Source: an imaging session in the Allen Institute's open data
# Fast motion gets a slow, primed answer in the upper layers of a running mouse's visual cortex

A sensory neuron is expected to respond most strongly when a stimulus begins, and more weakly when the stimulus is repeated. In the primary visual cortex of this mouse, the cells that signalled fast motion did the opposite on both counts. Their responses built up slowly, taking three times as long to rise as those of cells that preferred slow motion. They were also a third larger, on average, when stripes of the same orientation had just been shown, even if the cell had been silent during that earlier showing.

These cells were concentrated at the bottom of the imaged tissue. Higher up, more cells preferred moderate contrast. A tenth of all cells were active on an empty grey screen and shut off by strong patterns, and a small set fired when a fast pattern vanished. Raising the contrast or speed of a pattern mainly changed which cells were active, and barely changed how many.

## The circuit and the experiment

Layer 2/3 of the primary visual cortex receives input from layer 4, the main target of the visual thalamus, and passes its output to other cortical areas. Its excitatory pyramidal cells excite one another and are restrained by several classes of inhibitory neuron. Cells containing parvalbumin (PV) inhibit their cell bodies. Cells containing somatostatin (SST) inhibit their dendrites. Cells containing vasoactive intestinal peptide (VIP) inhibit the SST cells and so release the pyramidal cells.

In this four-month-old female mouse, excitatory cells of the Cux2 lineage made the calcium indicator GCaMP6f, which brightens when a cell fires, especially in bursts. Inhibitory cells were not labelled. A two-photon microscope at the Allen Institute followed a column of cortex 400 µm wide for 63 minutes, at eight depths from 75 to 250 µm, about 9.5 times a second.

The mouse had no task. It saw 1,092 striped gratings, each drifting in one of eight directions for two seconds, with one second of grey between them. Two blocks varied contrast from 5% to 80% at a drift rate of 1 Hz (one stripe cycle per second). They alternated with two blocks that varied drift rate from 1 to 15 Hz, or 25 to 375 degrees per second, at 80% contrast. There were also 28 blank trials and a six-minute grey interval. The mouse ran for 95% of the session, at a median of 29 cm/s, so this is a description of cortex during locomotion.

The column yielded 973 cells, counting only once those that showed up at two depths. Activity was very uneven. The busiest tenth produced 68% of the calcium signal, while a fifth gave fewer than three clear calcium transients in the hour. In all, 398 cells (41%) were tuned, meaning that they distinguished the gratings better than they did with trials shuffled. About two-thirds of these responded at least three times more strongly to their best direction than to its opposite.

## 1. Contrast and speed select different cells

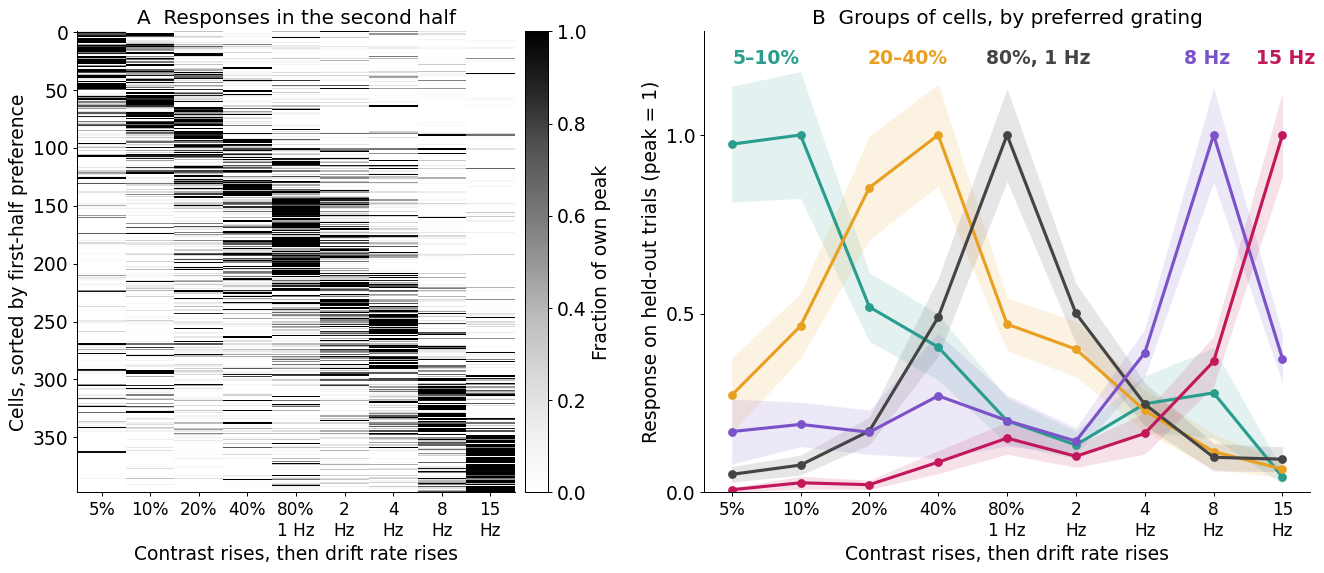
*Each cell's preference comes from one half of the session and its plotted responses from the other. Bands show standard errors.*

The tuned cells divided the gratings among themselves. Seventy-two preferred faint gratings (5–10% contrast), 80 preferred medium contrast (20–40%), 99 preferred strong, slow gratings (1–2 Hz) and 147 preferred strong, fast ones (4–15 Hz). These are convenient divisions of a continuum.

For many cells, more contrast meant less activity. At 80% contrast, faint-preferring cells gave only 20% of their best response, and medium-preferring cells gave 47%. The values were nearly the same, 22% and 50%, when running speed was held to a middle range. Drift rate was just as selective: cells that preferred 15 Hz gave 15% of their best response at 1 Hz.

As some cells dropped out, others took their place. At every contrast and drift rate, between 2.8% and 3.8% of cells were active during an average grating, against 2.5% on blank trials. Yet, with quiet and busy cells weighted equally, the activity patterns for the same direction at 5% and 80% contrast were almost unrelated (correlation 0.04), as were those at 1 and 15 Hz (0.07). Repeats of an identical grating correlated at 0.52 to 0.83.

The handover was not total. Direction could be read from the population on 74% of trials at 5% contrast and on virtually all trials at 80%, where chance is 12.5%. A readout fitted to the strong gratings still got 52% of the faintest ones right.

Other work offers a likely mechanism. Millman and colleagues (2020) found that VIP cells respond to low contrast and SST cells to high contrast, and that layer 2/3 holds more low-contrast pyramidal cells than deeper layers do. Rising contrast probably recruits inhibition that overtakes the excitation of each cell at a different point.

## 2. The column is organised by depth, and hardly at all sideways

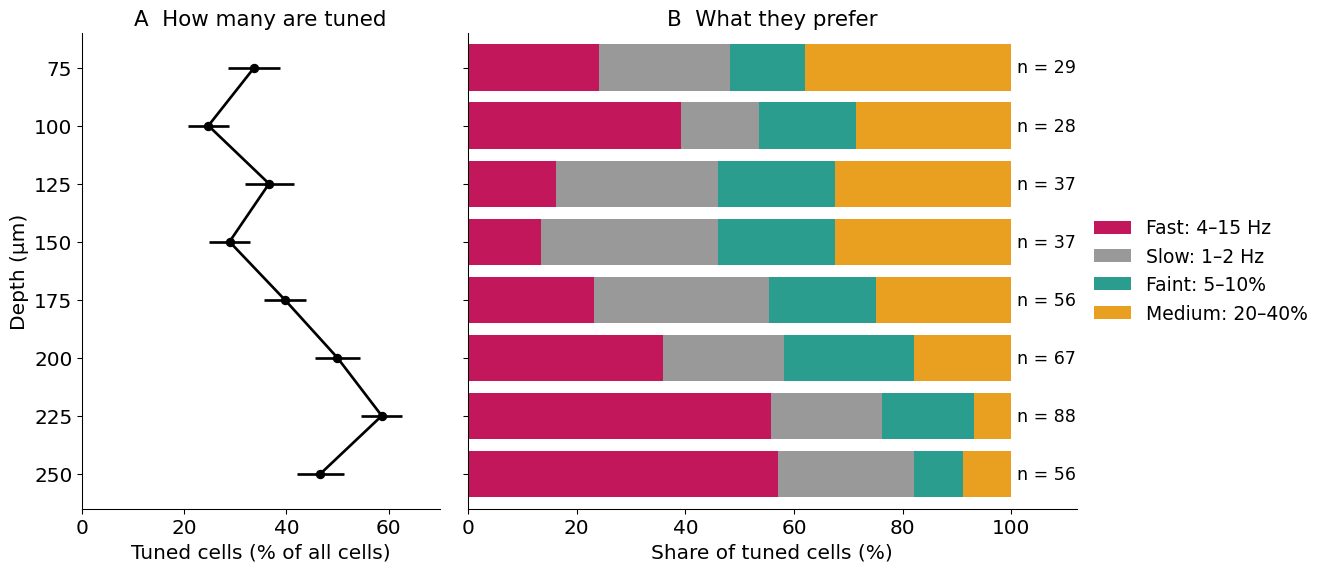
*Tuned cells become more common with depth, and their preferences shift. Error bars show standard errors.*

At 75–175 µm, 33% of cells were tuned. At 200–250 µm, 52% were, although silent cells may be easier to miss at depth. Much of the gain came from one group: fast-preferring cells rose from 22% to 50% of the tuned population. Medium-contrast cells went the other way, from 30% to 11%. Faint-preferring cells held steady, at 19% and 17%.

Both shifts appeared in each half of the session and on every side of the column. Measurement noise was similar at the two levels. The rise in fast cells was not smooth, however. It occurred mostly between 175 and 225 µm, and the small sample at 100 µm also held a fair number, 11 of 28.

Sideways distance predicted almost nothing. The tuning of two cells correlated at 0.002 on average, whether they stood 16–40 µm or more than 160 µm apart. A cell compared with itself across the session scored 0.70. Close neighbours at the same depth showed only a trace of likeness (0.02), in line with the weak clustering reported by Ringach and colleagues (2016). Shared fluctuations followed function far more than position. Trial-to-trial variations correlated at 0.11 between similarly tuned cells and at 0.006 between dissimilar ones.

Responsiveness is known to increase with depth (O'Herron and colleagues, 2020). Lower layer 2/3 cells also receive more input from layer 4, while upper cells draw more on their own layer (Weiler and colleagues, 2022). A reasonable guess is that fast motion needs strong direct input from layer 4, whereas a preference for medium contrast is built within layer 2/3. Depths are approximate, and the lowest cells may border on layer 4, which the Cux2 lineage also populates.

## 3. Fast gratings evoke the slowest responses

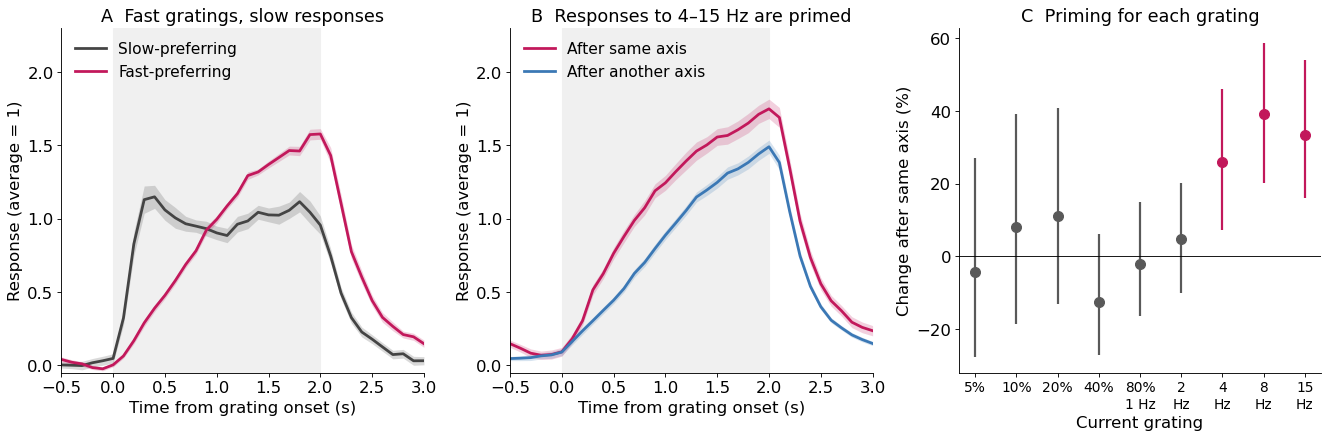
*Grey shading marks the grating. "Same axis" means that the previous grating had the same stripe orientation and moved in either direction. Bands show standard errors; bars show 95% intervals.*

Slow-preferring cells jumped at the start of their favourite grating, reaching half their peak in a median of 0.28 s. Fast-preferring cells took 0.82 s, and their average fluorescence was still climbing near the end of the two seconds (panel A). The slowing came as a step between 2 and 4 Hz, with no further delay at 8 or 15 Hz. Even cells responding to faint gratings were quicker, at 0.61 s.

The delay depended on the stimulus, and was not simply a trait of sluggish cells. Seventy-nine cells responded to both kinds of grating. They reached half their peak in 0.27 s at 1 Hz and in 0.79 s at their best fast rate. Running did not explain it either: the rise took about 0.8 s whether the mouse was speeding up or not.

Calcium accumulates during steady firing, which exaggerates any ramp. Firing estimated with this accumulation removed still showed the difference. In the first half-second, slow-preferring cells fired at 1.7 times their later rate and fast-preferring cells at half their later rate. The estimated firing of fast cells crested at about 1.3 s, so the last part of the climb probably belongs to the indicator.

The cortex was not blind in the meantime. By 0.2 s, the population already identified the direction of a fast grating on 72–80% of trials, against 88% at 1 Hz. The signal arrives promptly but grows slowly. Its cause may be bound up with the next finding.

## 4. One grating primes the response to the next

Among the 164 cells that responded well to fast gratings, responses were 33% larger when the preceding grating had the same orientation (95% interval 22–45%; 89 such trials against 235 others). The increase appeared in 115 of the cells and in both drift-rate blocks, at 31% and 37%. It was greatest early in the response, at 64%, and it shortened the time to half peak from 0.88 to 0.63 s (panel B). A primed cell behaved as if it had a head start on its ramp.

The memory was for orientation, with no need for the same direction or speed. A preceding grating moving the opposite way gave 38%, and one moving the same way gave 28%. A slow grating primed as well as a fast one, at 34%. Gratings rotated by 45° did no better than those rotated by 90°. The trace survived the one-second gap but had mostly gone after one more trial, when an uncertain 8% remained.

The four orientations did not share equally. With 20 to 25 primed trials each, three gained 36–64%, while the fourth, nominally vertical stripes, showed no overall gain.

The cell did not need to have fired. When it had shown no detectable transient during the preceding trial, priming was still 30%; when it had shown one, the gain was smaller and uncertain. This argues against leftover calcium as the cause. General arousal is also unlikely, since the mouse ran no faster on primed trials. The orientation of the following grating, which can have no influence, showed no effect.

Priming was clear only when the current grating was fast (panel C). For strong, slow gratings the change was 1%, with an interval of −11% to 13%. It remains open whether this distinction lies in the stimulus or in the cells. The 64 cells that responded well to both kinds gained 20% for fast gratings and 9% for slow ones, a difference within chance. There were signs of ordinary adaptation too. In the contrast blocks, responses to medium and strong gratings were 15% smaller after a 40–80% grating than after a faint one.

Heintz and colleagues (2022) showed that many pyramidal cells in this area gain sensitivity during sustained stimulation, and traced this to the balance of PV and SST inhibition. My guess is that one process produces both the ramp and the priming. Fast gratings would initially meet inhibition that is selective for orientation but indifferent to direction and speed. That inhibition would weaken with use and recover over a few seconds. This would explain how a grating can prime a cell without making it fire, though not why vertical stripes produced the usual slow ramp with so little priming.

A simpler idea, that slow-preferring cells tire and stop competing, fits less well. Cells that preferred slow drift also responded more, not less, to a primed fast grating. Strengthening of excitatory inputs below the firing threshold remains a real alternative.

## 5. A tenth of the cells carry most of the activity on a grey screen

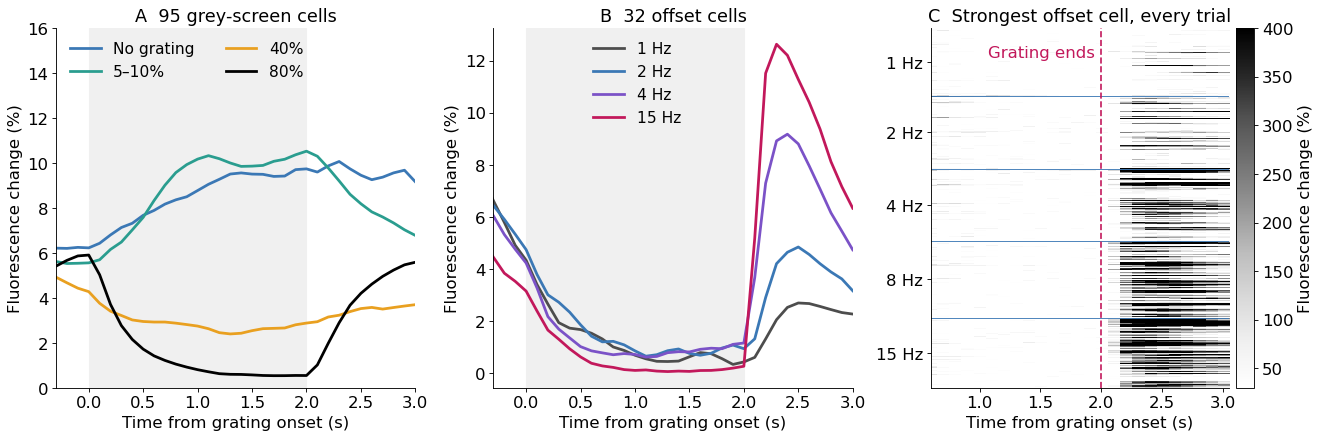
*Grey shading marks the grating. In B, activity before time zero is left over from the end of the previous grating. The cell in C is excluded from B.*

Ninety-five cells were at least three times more active during the long grey interval than during strong gratings. Although only 10% of the population, they produced 78% of the signal carried by clear calcium transients during that interval. Compared with blank trials, their activity was undiminished by faint gratings, fell to 30% at 40% contrast, and fell to 9% at 80% contrast (panel A). The suppression was just as deep when the mouse kept running quickly.

These cells occurred at every depth, with no steady trend. They included 32 of the 72 faint-preferring cells, and in these the best faint grating roughly doubled the average grey-screen activity.

A preference for faint patterns therefore often goes with being active when there is no pattern at all. Such cells probably sit near threshold in the running animal, where weak input can drive them and the inhibition recruited by strong input shuts them off. Their profile resembles that described for VIP cells, so they may be the pyramidal cells that depend most on VIP-mediated release. Their near silence helps explain why strong gratings add so little to the total number of active cells.

## 6. Some cells announce that a fast grating has ended

Ninety-four cells became more active when a fast grating disappeared. Many were simply resuming their grey-screen activity. Thirty-three, however, overshot their grey-screen level more than threefold, peaking about 0.3 s after the grating ended.

These offset cells cared about the speed of what had vanished. Leaving aside the strongest cell, their response was about five times larger after 15 Hz than after 1 Hz (panel B). Among offset cells picked in one half of the session without regard to drift rate, about 80% favoured fast endings in the other half. They cared much less about orientation. On a scale from 0 for indifference to 1 for a single orientation, they scored 0.31, against 0.94 for cells responding during fast gratings. Their responses were about equal whether or not the mouse accelerated afterwards.

The most striking cell lay 150 µm deep (panel C). It was almost silent during gratings and during prolonged grey. It fired after 5% of 1 Hz gratings, 34% at 2 Hz, 61% at 4 Hz, 81% at 8 Hz and 87% at 15 Hz, and it did so for all eight directions. A second cell, at 225 µm, was more exacting. It marked 38% of 15 Hz endings and 4% of 1 Hz endings, and gave no transient in six minutes of grey.

Such cells recall the "mismatch" neurons that respond when visual flow halts during running, although here the stripes vanished rather than stood still. Muzzu and Saleem (2021) showed that responses to an unexpected halt can occur without any coupling between running and the stimulus. Here too the gratings were independent of the mouse, and they always ended on schedule, so surprise is an unlikely explanation. Rebound from broadly tuned inhibition is a plausible cause. It would fit the idea that fast gratings recruit especially strong inhibition, although that inhibition was never observed directly.

## 7. The mouse stopped reacting, but the cells kept responding

In the first block, a strong, slow grating made the mouse brake from 34 to 17 cm/s within a second. It slowed to the same 17 cm/s in the second and third blocks, although from lower starting speeds of 31 and 27 cm/s. In the last block, which began 48 minutes in, the braking all but vanished, leaving a brief dip of 2 cm/s.

The cortex changed much earlier. In the first five minutes, responses to that same grating were about 1.7 times their later size, while responses to faint gratings showed no such excess. They then settled, and each later block averaged within about 10% of the same level. The braking thus disappeared some 40 minutes after the layer 2/3 signal had levelled off. Habituation downstream, or in a parallel visual pathway, could explain this. So could fatigue or a change in arousal, since the mouse ran more evenly throughout the last block.

Movement itself did matter to the cells. On the 25 usable trials with strong gratings in which the mouse was nearly still, responses were only 50–60% of their running size. This agrees with the well-known boost that locomotion gives to visual cortex, but it rests on few trials.

## What this session can and cannot say

These measurements come from one column in one mouse that almost never stood still. Pupil size and eye movements were not available, and the indicator can miss isolated spikes, so a silent cell may not have been entirely silent. Drift rate was varied only at high contrast, and contrast only at slow drift. With a single stripe width, a preference for speed cannot be told from a preference for rapid flicker. Priming emerged from several comparisons of stimulus history and needs repeating in another mouse. Every inhibitory mechanism proposed here is an inference from the behaviour of excitatory cells.

The main guess is testable. If fading inhibition underlies the ramp and the priming, inhibitory input to a fast-preferring cell should decline during a fast grating. It should also start lower after a grating of the same orientation, whichever way that grating moved.

